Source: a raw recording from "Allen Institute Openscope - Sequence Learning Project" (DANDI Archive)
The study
Head-fixed mice on a running wheel passively watch three 2 s natural movie clips (A, B, C) while two-photon imaging covers four visual cortical areas at two depths each. Random-order sessions come before and after training on the fixed sequence A-B-C. The study asks whether cortical neurons come to predict a learned sequence.

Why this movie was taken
It is one of many recordings, not chosen for its content; a random-order session with no earlier training on record. Awake male mouse 680787, 96 days old, Cux2-CreERT2;Camk2a-tTA;Ai93(GCaMP6f); primary visual cortex, 269 µm deep, 34 min into the session. GCaMP6f in upper-layer excitatory neurons brightens when a cell fires. Left: fluorescence, fixed contrast. Right: same field, dF/F against each pixel's clip median, 0% (black) to +61% (white). Speckle is noise. One plane, 1.21 µm per pixel, 142 frames about 0.42 s apart (each averages 4 raw frames), 0-59.26 s; motion-corrected and smoothed. Onsets (s): C -1.3, 0.8, 8.8, 24.8, 32.8; B 2.8, 16.8, 18.8, 20.8, 36.8, 46.8, 58.8; A 4.8, 14.8, 28.8, 38.8, 40.8, 44.8, 50.8, 54.8, 56.8; grey 6.8, 10.8, 12.8, 22.8, 26.8, 30.8, 34.8, 42.8, 48.8, 52.8. Running: 22-35 cm/s (3 s means).

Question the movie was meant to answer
Which V1 cells are active, when, and does their activity relate to the clips or grey screen before training?

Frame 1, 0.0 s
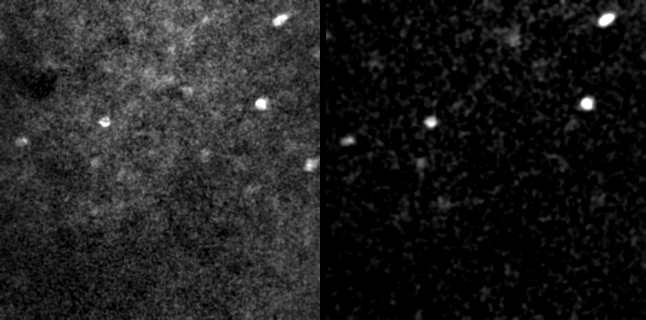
The system is a patch of excitatory neurons in layer 2/3 of mouse primary visual cortex. These cells combine thalamic and layer 4 visual drive with recurrent, feedback and neuromodulatory input, while local inhibition keeps firing sparse. Spikes open voltage-gated calcium channels, and the calcium that enters brightens GCaMP6f within tens to hundreds of milliseconds, then is cleared over several hundred, so brightness reports recent spiking rather than single spikes. The experiment asks which cells respond to each clip or to grey before this mouse has learned any order. The animal is running, which in other V1 studies raises the gain of many neurons, so locomotion could drive activity as well as the images.

About 1.3 s into clip C, the population is sparsely active. Three soma-sized cells are well above their own medians, a fourth at the far left is more weakly raised, and most of the field stays near baseline. A cell at the right edge is bright in raw fluorescence but not in dF/F, so it is near its usual level, perhaps from strong expression or sustained firing. Diffuse neuropil glow surrounds the cells, and the dark round gap is probably a blood vessel. One frame cannot show whether clip C caused this firing; repeats will test that.

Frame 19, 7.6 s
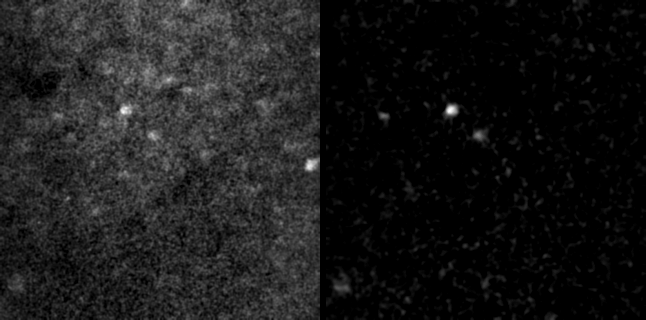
Layer 2/3 hands activity from one small set of neurons to another, with most cells silent at any moment. The right-edge neuron stays bright in raw fluorescence throughout, so strong expression or sustained firing still fits.

The neurons bright at 0 s mostly fade. As clip C repeats, two lower-central neurons fire strongly by 0.8 s, fade, and fire together again at 2.5-2.9 s, across the switch to B; a top-edge cell peaks between them at 1.3-1.7 s. The top-right cell does not reappear late in this repeat. The right-side cell does, weakly, 1.3 s into C, the phase at which it was bright in the first C, but it fires harder late in B, so it is not C-specific. Of the cells seen 0.2 s into A, some carry calcium from B, but a lower-central one was dark in the previous frame and so fired at the switch.

Diffuse signal rises around 3.8-5.0 s, then falls, probably reflecting shared neuropil input or slight running-related brain motion.

One cell, active late in A, is at the display ceiling 0.3 s into grey and still strong at 0.8 s; continued firing and slow clearance from a saturated level both fit. A neighbour equally bright as A ended has mostly faded by then.

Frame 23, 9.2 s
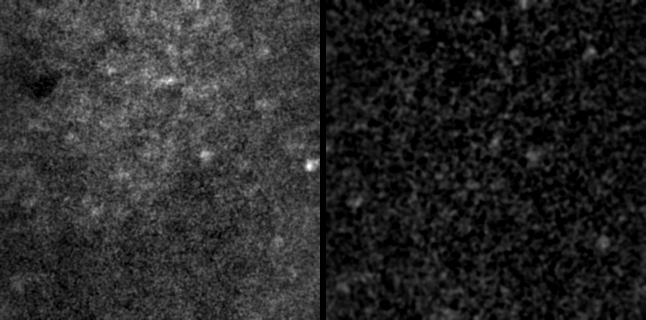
Upper-layer V1 falls nearly silent late in the grey screen, then shared activity rises across the field as clip C begins. The bright cell from the A-to-grey transition dims by 8.0 s and is near baseline by 8.4 s, as does its dimmer neighbour. That drop fits firing that stopped and calcium being cleared, so these cells did not fire throughout grey; a brief response to A's offset remains possible.

One cell at the lower left behaves differently: it brightens by 8.0 s, stays up through most of grey, and fades by 9.2 s. It may prefer a blank screen or be firing spontaneously; later grey periods will tell.

At 9.2 s, 0.4 s into C, the diffuse signal lifts broadly and a few scattered somata rise weakly. The timing suggests visually driven axons and dendrites in the neuropil, with few cells yet firing strongly, but a running-related state change or slight focus shift could look similar.

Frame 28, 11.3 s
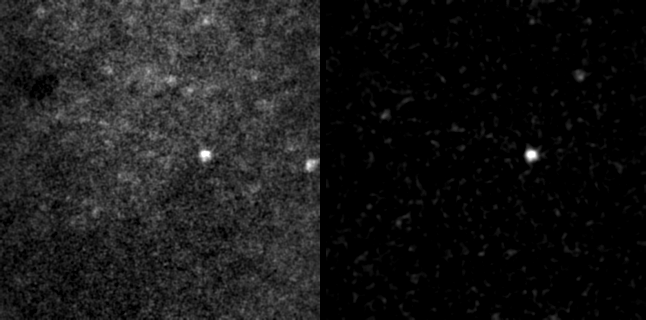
Clip C now recruits a few layer 2/3 neurons at different times. One central cell dominates: faint at 9.2 s, it holds a moderate level at 9.7-10.1 s, then jumps to strong calcium signal by 10.5 s. These two steps suggest a first group of spikes followed by a larger burst late in the clip. It remains bright 0.5 s into grey, but its signal reaches the top of the display range, so slow decay after C and continued firing cannot be separated. A process or adjacent cell beside it is active briefly around 10.1-10.5 s.

Other neurons fire more briefly. One brightens at 9.7 s and has lost about half its signal by 10.1 s, as expected from a few spikes; it sits where the dimmer cell fired at the earlier switch from A to grey, so it is not tied to one event. A cell near the top edge appears 1.3 s into C, peaks at 10.5 s and is almost baseline by 11.3 s. It lies about 25 µm from the top-edge cell of the previous C, so the similar latency is not one neuron repeating.

Diffuse signal declines during C and further into grey, fitting a visual onset response better than sustained drive, though running remains possible.

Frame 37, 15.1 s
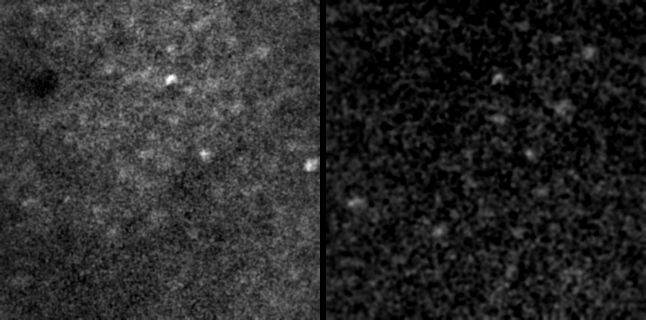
Layer 2/3 neurons fire strongly with no movie on screen, so this activity has a source other than the current image: recurrent input, running-related modulation or a blank-screen response are all possible. The neuron left of the central cell is dark at 11.8 s but reaches the display ceiling by 12.6 s, over a second into grey. It then fades over about 2 s, fitting a burst that tapers off while calcium is cleared. An upper-central neuron rises with it, from 12.2 s to a peak at 13.0 s, so the two may share drive. A neuron to the lower right is active only around 11.8-12.6 s.

The central neuron dims by 12.6 s but then holds nearly level from 13.0 to 14.3 s. GCaMP6f clearance alone would not give that plateau, so it probably kept firing in grey, weakening a purely C-driven reading.

At 15.1 s, 0.3 s into A, both central neurons have faded, while diffuse signal rises broadly and scattered somata brighten weakly. This second rise after a clip onset supports visual drive to the neuropil, though a smaller lift at 12.2-12.6 s, during grey, shows that internal state or motion contributes too.

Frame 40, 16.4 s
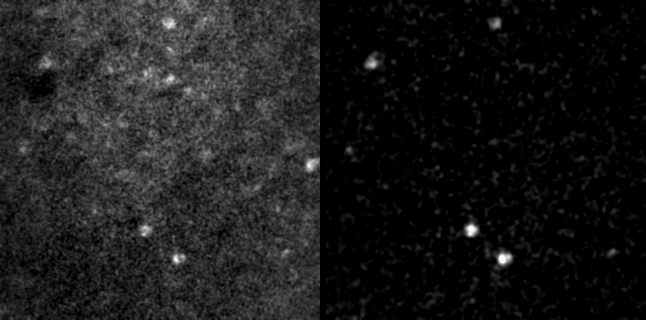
Layer 2/3 shifts from a weak shared response at the start of clip A to strong firing in a few neurons late in the clip. Between 16.0 and 16.4 s, about 1.2-1.6 s into A, two lower-central cells jump from near baseline to strong calcium signal, and a cell beside the presumed vessel brightens with them. So abrupt a rise fits bursts of spikes, and the shared timing suggests a common drive, perhaps one image feature or recurrent input. The top-edge cell climbs more gradually from 15.6 s, while a lower-right cell appears by 15.6 s and then fades.

The diffuse signal falls as these cells brighten, as it did during C, supporting a brief onset response in the neuropil. It also argues against field-wide motion or a general gain increase as the cause.

These top-edge and lower-central cells lie 20 µm or more from those active when C repeated, so A has recruited other neurons. The vessel-side cell was also active around the first switch from C to B, so it is not A-specific.

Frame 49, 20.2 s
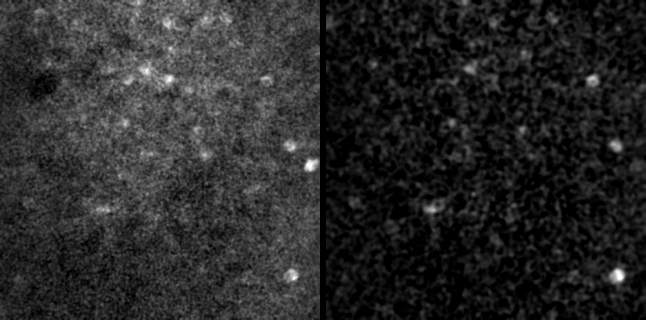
Layer 2/3 now shows its first good candidate for a B-linked cell. A lower-right neuron is dark 0.9 s into the first B and strongly active at 1.7 s. It fades early in the second B, then fires strongly again by 1.4 s. The matching phase suggests a late feature of B, though two repeats are few and other clips must be checked.

The right-edge neuron bursts hard by 17.2 s, 0.4 s into B, with calcium filling dendrites that run out from its soma in several directions, probably through back-propagating spikes. Its signal then declines over 1-2 s and is near baseline late in the second B, when the first B had left it raised, so the burst was not a reliable B response. A left-side neuron at the display ceiling as the first B begins fades within a second.

The top-edge and vessel-side cells, seen late in A, brighten again around the B-to-B switch, so neither is A-specific.

Diffuse signal is high well into the second B, so my brief-onset account was too narrow: B content or internal state may drive neuropil later.

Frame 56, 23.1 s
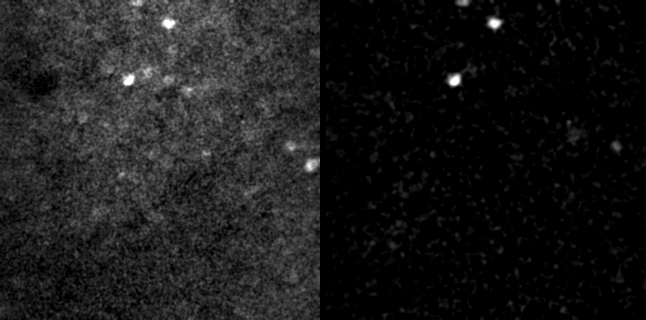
Layer 2/3 repeats part of its activity pattern when clip B runs a third time, strengthening the case for B-linked firing. The lower-right neuron fades at the B-to-B switch, then rises again 1.5 s into the third B, though more weakly. The right-side neuron just above the constantly bright edge cell was raised at the same phase of the second B and now peaks strongly there. A lower-left cell also returns, about 1.1-1.5 s in. The upper-right neuron does not return, so not every cell active late in the second B follows the clip.

An upper-central neuron reaches the display ceiling by 21.0 s and stays bright into grey. Two seconds outlasts simple GCaMP6f clearance, so it probably kept firing, perhaps through recurrent input. A top neuron brightens around both ends of B, whether B or grey follows, hinting at a late-B feature.

Diffuse signal falls sharply by 0.3 s into grey, supporting visually driven neuropil, though a drop in arousal could contribute.

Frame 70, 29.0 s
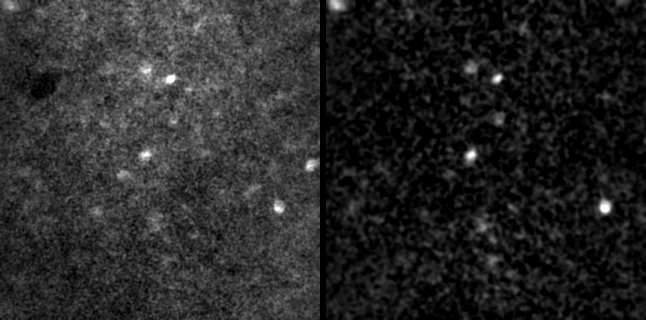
Layer 2/3 falls almost silent in grey, and clip C then brings back the diffuse signal and brief firing in a new set of neurons. The two neurons brightest after B lose nearly all their calcium signal by 24.0 s, so neither fires throughout the blank screen.

Diffuse signal rises by 0.4 s into C, is still high at 1.3 s, drops around the return to grey and rises again 0.2 s into A. That alternation strengthens the case for visually driven neuropil. A left-central neuron bursts 0.8 s into C and fades; at 1.7 s another left-central and an upper-central neuron are strongly active. The central neuron that dominated the earlier C stays quiet, so its response was not reliable.

Two central neurons instead fire strongly by 28.2 s, well into grey. They are the pair that rose together at 12.6-13.0 s, again more than a second after a C ended, hinting at a delayed offset response or a shared internal drive. A lower-right neuron, not yet active at 28.2 s, is strong at 28.6-29.0 s. Its rise began before A, so A did not start it; it lies well away from the B candidate.

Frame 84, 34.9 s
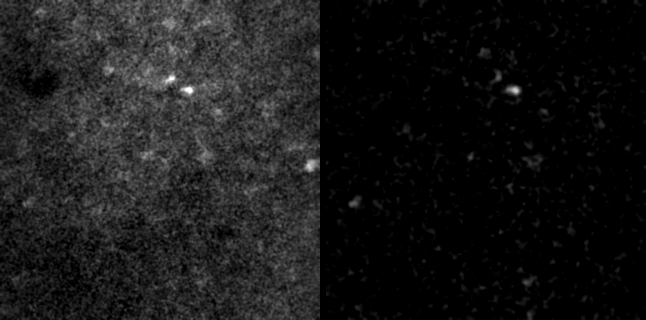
Two central layer 2/3 neurons now fire in repeated bursts that do not belong to one clip. Both dim during A. The lower one is near baseline as A ends and jumps to the display ceiling 0.3 s into grey, then falls by 31.9 s as its upper neighbour rises. The upper one is already strong late in grey, so C did not start it; the lower one bursts again in the frame that spans the switch to C, so C cannot be excluded there. Both fade by 34.9 s. Bursts after both C and A weaken a pure C-offset idea. Grey-linked firing is possible, but silence late in the grey after B suggests recurrent or internal drive.

The lower-right neuron loses its strong signal by 29.8 s, fitting a brief burst before A. A right-side neuron fires 0.8-1.2 s into C; it sits about one soma from the B-linked cell, so it is probably a neighbour and leaves that link open.

Diffuse signal falls within A but remains raised 1.2 s into C, as in the previous C, suggesting clip content shapes neuropil drive. It is low at 34.9 s. A neuron beside the upper central cell peaks at 34.5 s, 1.7 s into C, the phase at which it fired in the previous C, though it also fired late in a B.

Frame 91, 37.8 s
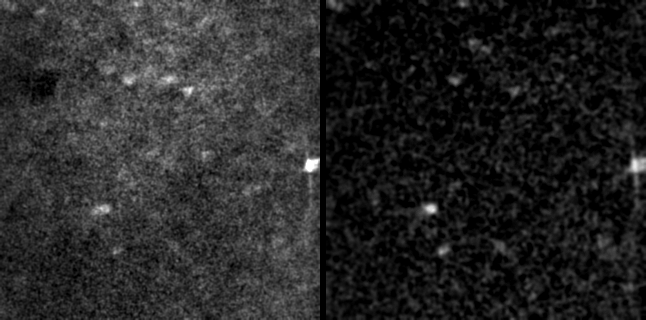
Layer 2/3 goes from sparse, one-at-a-time firing in grey to a shared rise during clip B. An upper-right neuron lights only around 35.3 s, fitting a brief burst. It also flickered about 0.5 s into the grey after both earlier Cs and 0.7 s into the grey after A, so it is a weak grey-onset candidate. The vessel-side neuron then rises by 36.1 s and fades, without any new image.

At 37.0 s, 0.2 s into B, lower-left, lower-right and top-right neurons are already strong; the top-right one peaked at 36.6 s, so it probably started before B. The lower-right one fades by 37.8 s; it lies about 40 µm from the late-B candidate and fired weakly early in the second B, hinting at an early-B feature. Lower-left signal dims, then returns slightly displaced, probably from an adjacent neuron.

The right-edge neuron surges 1.0 s into B, somewhat later than its 17.2 s burst, reviving a B link that I dismissed too firmly. Adaptation might explain weaker firing in immediate repeats. A thin process again lights with the soma, as the dendrites did in that first burst.

Diffuse signal edges up by 36.1 s but climbs mainly during B, supporting visual drive added to internal state.

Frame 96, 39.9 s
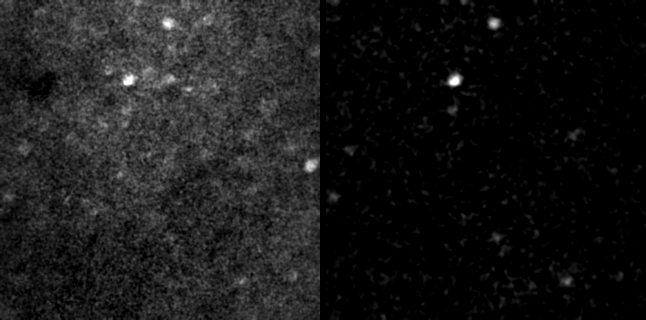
Layer 2/3 swaps one active set for another as clip B gives way to A at 38.8 s. Late in B, the right-edge neuron loses its excess calcium within about a second, fitting a brief burst. The lower-left neuron fades by 38.7 s. Two lower-right neurons become active 1.4-1.9 s into B; one sits exactly where the late-B candidate fired in the three Bs from 16.8 s, so late-B firing regains support. A far-left neuron also appears just before the switch and lingers dimly into A, so A did not trigger it.

During A, an upper-left neuron goes from near baseline to the display ceiling between 39.1 and 39.5 s, as expected from a burst. It is the neuron that stayed bright through the third B and into grey, so it is not A-specific. A top neuron is faint at first, then strong 1.1 s into A; it is the one that fired late in the As at 14.8 and 28.8 s, though also around the Bs.

Diffuse signal falls across the switch instead of rising, so a new clip alone does not guarantee neuropil drive; B content, adaptation or arousal could explain this.

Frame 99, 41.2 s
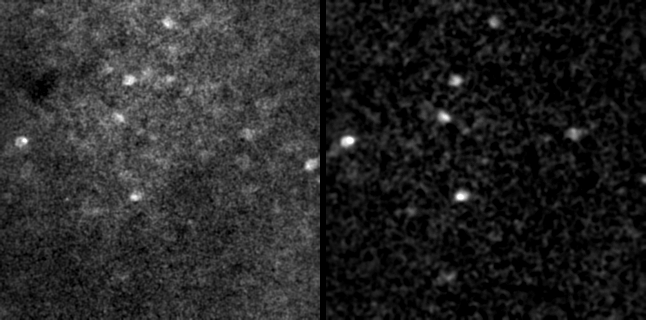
Layer 2/3 changes its active set as clip A repeats immediately, with some neurons spanning the switch and others starting after it. The upper-left neuron loses nearly all its calcium signal by 40.8 s, then brightens again 0.4 s into the second A. It also rose early in the first A, between 0.3 and 0.7 s, so it is now a candidate for an early-A feature, although it also fired through the third B and the second response looks weaker so far.

The top and right-side neurons peak at the switch and are dimmer by 41.2 s, fitting firing late in the first A. At the far left two adjacent neurons take turns: one is active at 40.3 s, 1.5 s into A, the phase at which it fired in the A at 28.8 s; its neighbour rises in the frame spanning the switch and reaches the display ceiling at 41.2 s, so the new onset may have helped drive it. A left-central and a lower-central neuron jump from near baseline within 0.4 s, as expected from bursts; the lower-central one also fired 0.2 s into the first A of the recording.

Diffuse signal is already raised in the frame that spans the switch, too close to credit the repeat alone. Late-A content or arousal could contribute.

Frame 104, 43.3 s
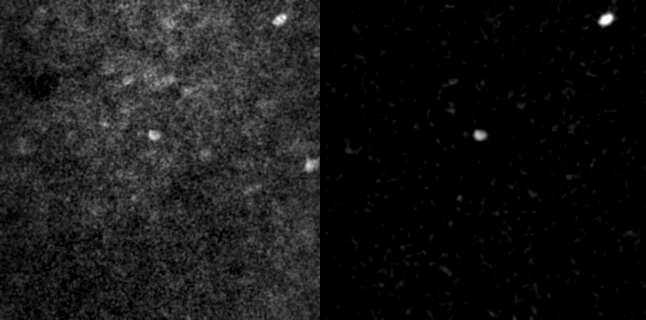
Layer 2/3 passes activity through a chain of briefly firing neurons as clip A repeats, then nearly falls silent as grey begins. The upper-left neuron reaches the display ceiling 0.8 s into A and fades over the next second, so my earlier impression of a weaker repeat was premature. Matching timing in two consecutive A clips strengthens the case for an early-A feature. An upper-central neuron and one just beside the left-central cell peak later, near 1.2 s; the second of these also fired strongly in the first A, from 0.7 s on. The lower-central burst is nearly gone by 0.8 s. At the far left, the late-A neuron returns at 1.2-1.6 s.

A central neuron jumps to the ceiling in the frame that begins the grey, perhaps from firing at the very end of A, then dims. It also fired at the first A-to-grey switch, but not at the one between, so that link is partial. A top-right neuron then bursts 0.5 s into grey. It fired 0.7 s into the grey after the previous A too, so it may respond to grey onset after A.

Diffuse signal falls during A, again favouring clip content, though arousal could contribute.

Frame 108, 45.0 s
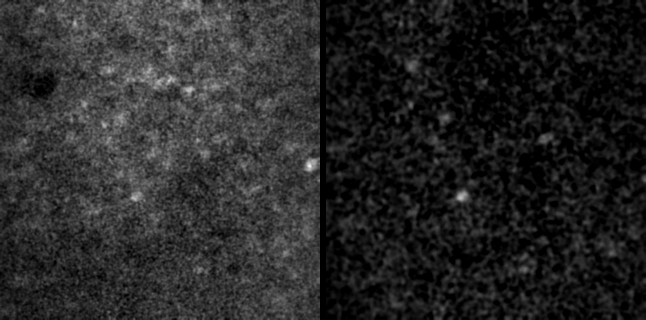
Layer 2/3 stays nearly silent through grey apart from a few brief bursts, then a weak shared response rises as clip A begins. The top-right neuron drops from the display ceiling at 43.3 s to a faint trace by 44.1 s, and the central neuron fades just as fast. Both fit firing that stopped and calcium being cleared, so neither fires throughout grey.

An upper-left neuron then rises from faint at 43.7 s to a peak at 44.1 s and is fading before A starts, with a weaker cell above it by 44.6 s. It lies about 50 µm from the early-A candidate, which stays near baseline here, so this burst, probably from recurrent or internal drive, says nothing against that link.

Diffuse signal stays low throughout grey and lifts across the field only at 45.0 s, 0.2 s into A, with the field laterally steady. That timing supports visual drive to neuropil. The lower-central neuron that burst early in the previous A, faint during grey, strengthens in the same frame; A may have boosted firing that was already under way.

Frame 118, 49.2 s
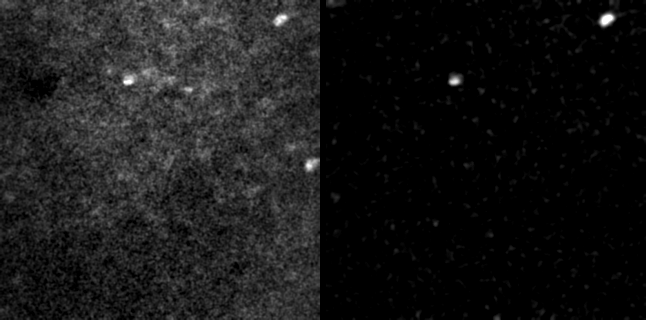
Layer 2/3 now repeats several B-linked features, then switches sharply as grey returns. The lower-right neuron fires 1.5 s into B, the same site and phase as in the four preceding Bs, so late-B firing is well supported. A lower-left neuron lights 0.7-1.1 s in, where a weak cell fired 1.0 s into the previous B, but the lower-left neurons that fired in earlier Bs stay silent. No strong right-edge burst appears near 1 s, and this B follows A, so adaptation to an immediate repeat cannot explain that failure.

The upper-left early-A neuron is bright 1.0 s into A, dims, then reaches the display ceiling by 0.7 s into B and holds it. It did the same in the third B, so it is not A-specific. The far-left late-A neuron returns 1.4 s into A.

The top-right neuron bursts 0.4 s into grey. Similar bursts followed two of the earlier As, so a grey-onset response is now more plausible, though not every grey showed it.

Diffuse signal falls through A, climbs from 0.7 s into B to a late peak, then collapses in grey, favouring drive by clip content over onset alone; arousal could contribute.

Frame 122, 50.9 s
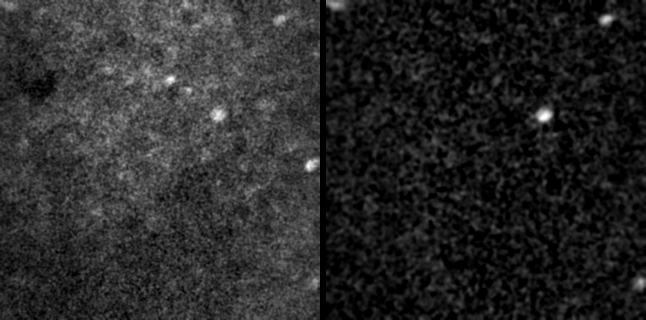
Layer 2/3 keeps one neuron active through most of grey while the rest fall quiet, then activity recovers before clip A arrives. The top-right neuron stays at the display ceiling to 50.0 s and fades only by 50.9 s. That outlasts its burst in the grey after A, so it probably fired for longer this time; if its activity is triggered by grey onset, its duration varies. The upper-left neuron loses most of its signal by 49.6 s, as expected when firing stops.

Late in grey, a top-left neuron and one at the lower-right edge become active. A central neuron is faintly raised at 50.4 s and strong at 50.9 s. It may have begun firing before A, but each frame averages about 0.4 s and this one spans the onset, so A could have driven the main burst.

Diffuse signal is lowest at 49.6 s and climbs steadily through the second half of grey, unlike the rise confined to A at 45.0 s. This favours internal state or recurrent input over clip onset, though slight brain motion could contribute.

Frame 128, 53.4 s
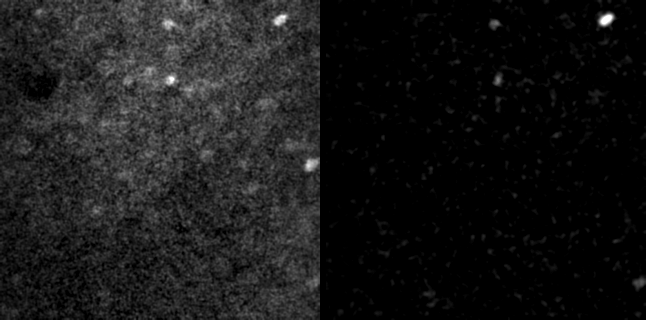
Layer 2/3 now repeats both an early-A pattern and a grey-onset burst, the clearest links to visual events so far. By 0.5 s into A, two upper-left neurons and a lower-central one jump from near baseline to strong calcium signal. The lower-central burst is mostly gone by 0.9 s, close to its timing in the A at 40.8 s. The right-hand upper-left neuron peaks near 0.9 s and decays over about a second, again close to that A. If these are the same cells, an early-A feature probably drives them, although the upper-left candidate also fired in B and grey. A top neuron joins 1.7 s into A, supporting late-A firing.

The upper-right neuron, which faded during A, rises 0.2 s into grey and reaches the display ceiling by 0.6 s. This return strengthens a response to grey onset after both A and B.

The central neuron fades early, so A did not sustain it. Diffuse signal is highest early in A and falls into grey, fitting early-A drive added to internal state.

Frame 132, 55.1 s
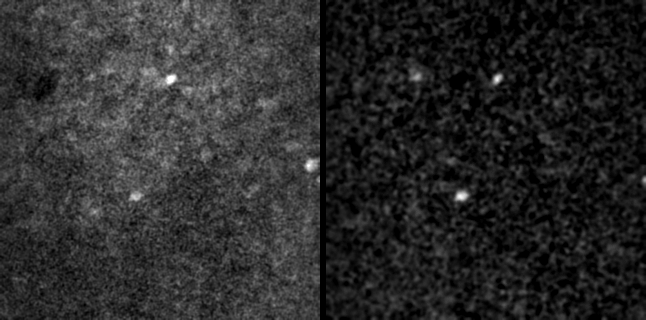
Layer 2/3 closes its grey-onset burst, sustains one neuron through late grey, then answers clip A with a shared onset response much like those of earlier As. The top-right neuron dims steadily from its ceiling and is gone by 54.6 s, so this burst was brief, as in the grey after A at 42.8 s. An upper-central neuron, already bright in raw fluorescence, climbs to a peak at 54.2 s and stays raised into A. It is the upper member of the central pair that fired in earlier greys. A began too late to have caused this rise, so recurrent or internal drive is likely.

By 0.3 s into A, a lower-central neuron jumps from baseline to strong calcium signal and an upper-left one rises weakly. Both are the cells that burst early in the previous A, which strengthens that link, especially for the lower-central neuron, now early in a fifth A and silent through this grey.

Diffuse signal edges up from 54.2 s but rises mostly after A begins, supporting visual drive to neuropil on top of a slow state change; slight axial brain motion may contribute.

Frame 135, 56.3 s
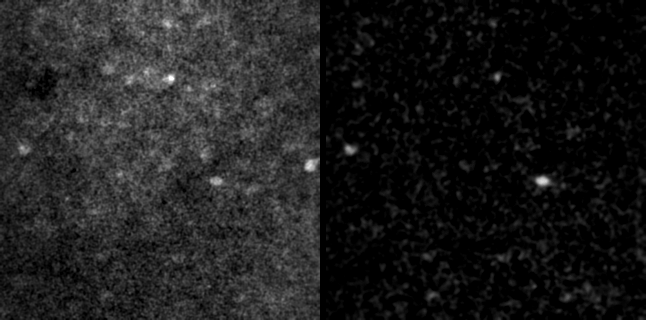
Layer 2/3 runs through clip A as a relay of briefly firing neurons, and the early-A group again switches off on schedule. The lower-central neuron holds its calcium signal to 0.7 s into A and is gone by 1.1 s, so its burst is early and short, as in previous As. The left-hand upper-left neuron also fades by 1.1 s. Its right-hand neighbour, the earlier early-A candidate, peaks only weakly around 0.7 s, so its timing repeats while its strength varies.

A vessel-side neuron joins at 0.7 s, then a top neuron and a bottom-edge one at 1.1 s. The bottom one drops to a faint trace within 0.4 s, fitting a very brief burst. By 1.5 s a central neuron and a far-left one take over. The far-left one has fired 1.3-1.6 s into every A shown, weakly in some, which makes it the most consistent late-A cell so far. The central one is a cell that fired with C at 0.8 and 2.5-2.9 s, not the one bright just after earlier As, so it adds nothing to a late-A link.

The upper-central neuron dims steadily, so A did not sustain it. Diffuse signal falls after 0.7 s, again favouring early-A drive, though arousal could contribute.

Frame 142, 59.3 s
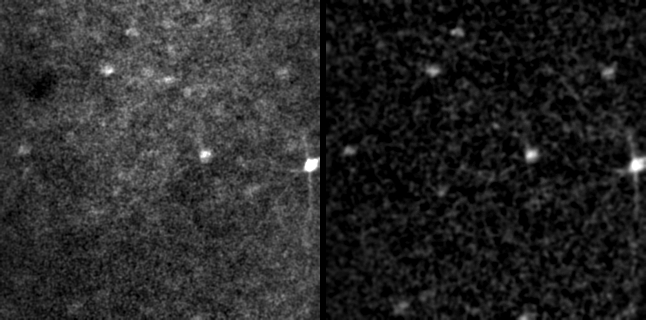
Layer 2/3 repeats its late-A pattern when clip A runs again, then produces a strong right-edge burst as B starts. The far-left neuron and a bottom-edge one, active late in the first A, fade and return by 1.6 s into the second; a top neuron joins them. A left-central neuron bursts 0.8-1.2 s in, as it did in the As at 4.8 and 40.8 s, but the lower-central and upper-left early-A neurons stay quiet, so a repeat does not recruit all of the group. The lower of two central neurons only decays, while its upper neighbour bursts at 57.6 s, falls to near baseline by 58.4 s and rises again; both falls are within the range of calcium clearance here, so it probably fired twice.

The right-edge neuron begins to rise at the switch and reaches the display ceiling 0.5 s into B, its third burst in B and close to the phase of the first. Thin processes again radiate from it in several directions, as expected of dendrites filled with calcium.

Diffuse signal lifts early in both clips, fitting visual drive. Before training, a few cells fire at a repeatable moment of a clip, the far-left late-A neuron most clearly; many others fire inconsistently, leaving room for internal drive.

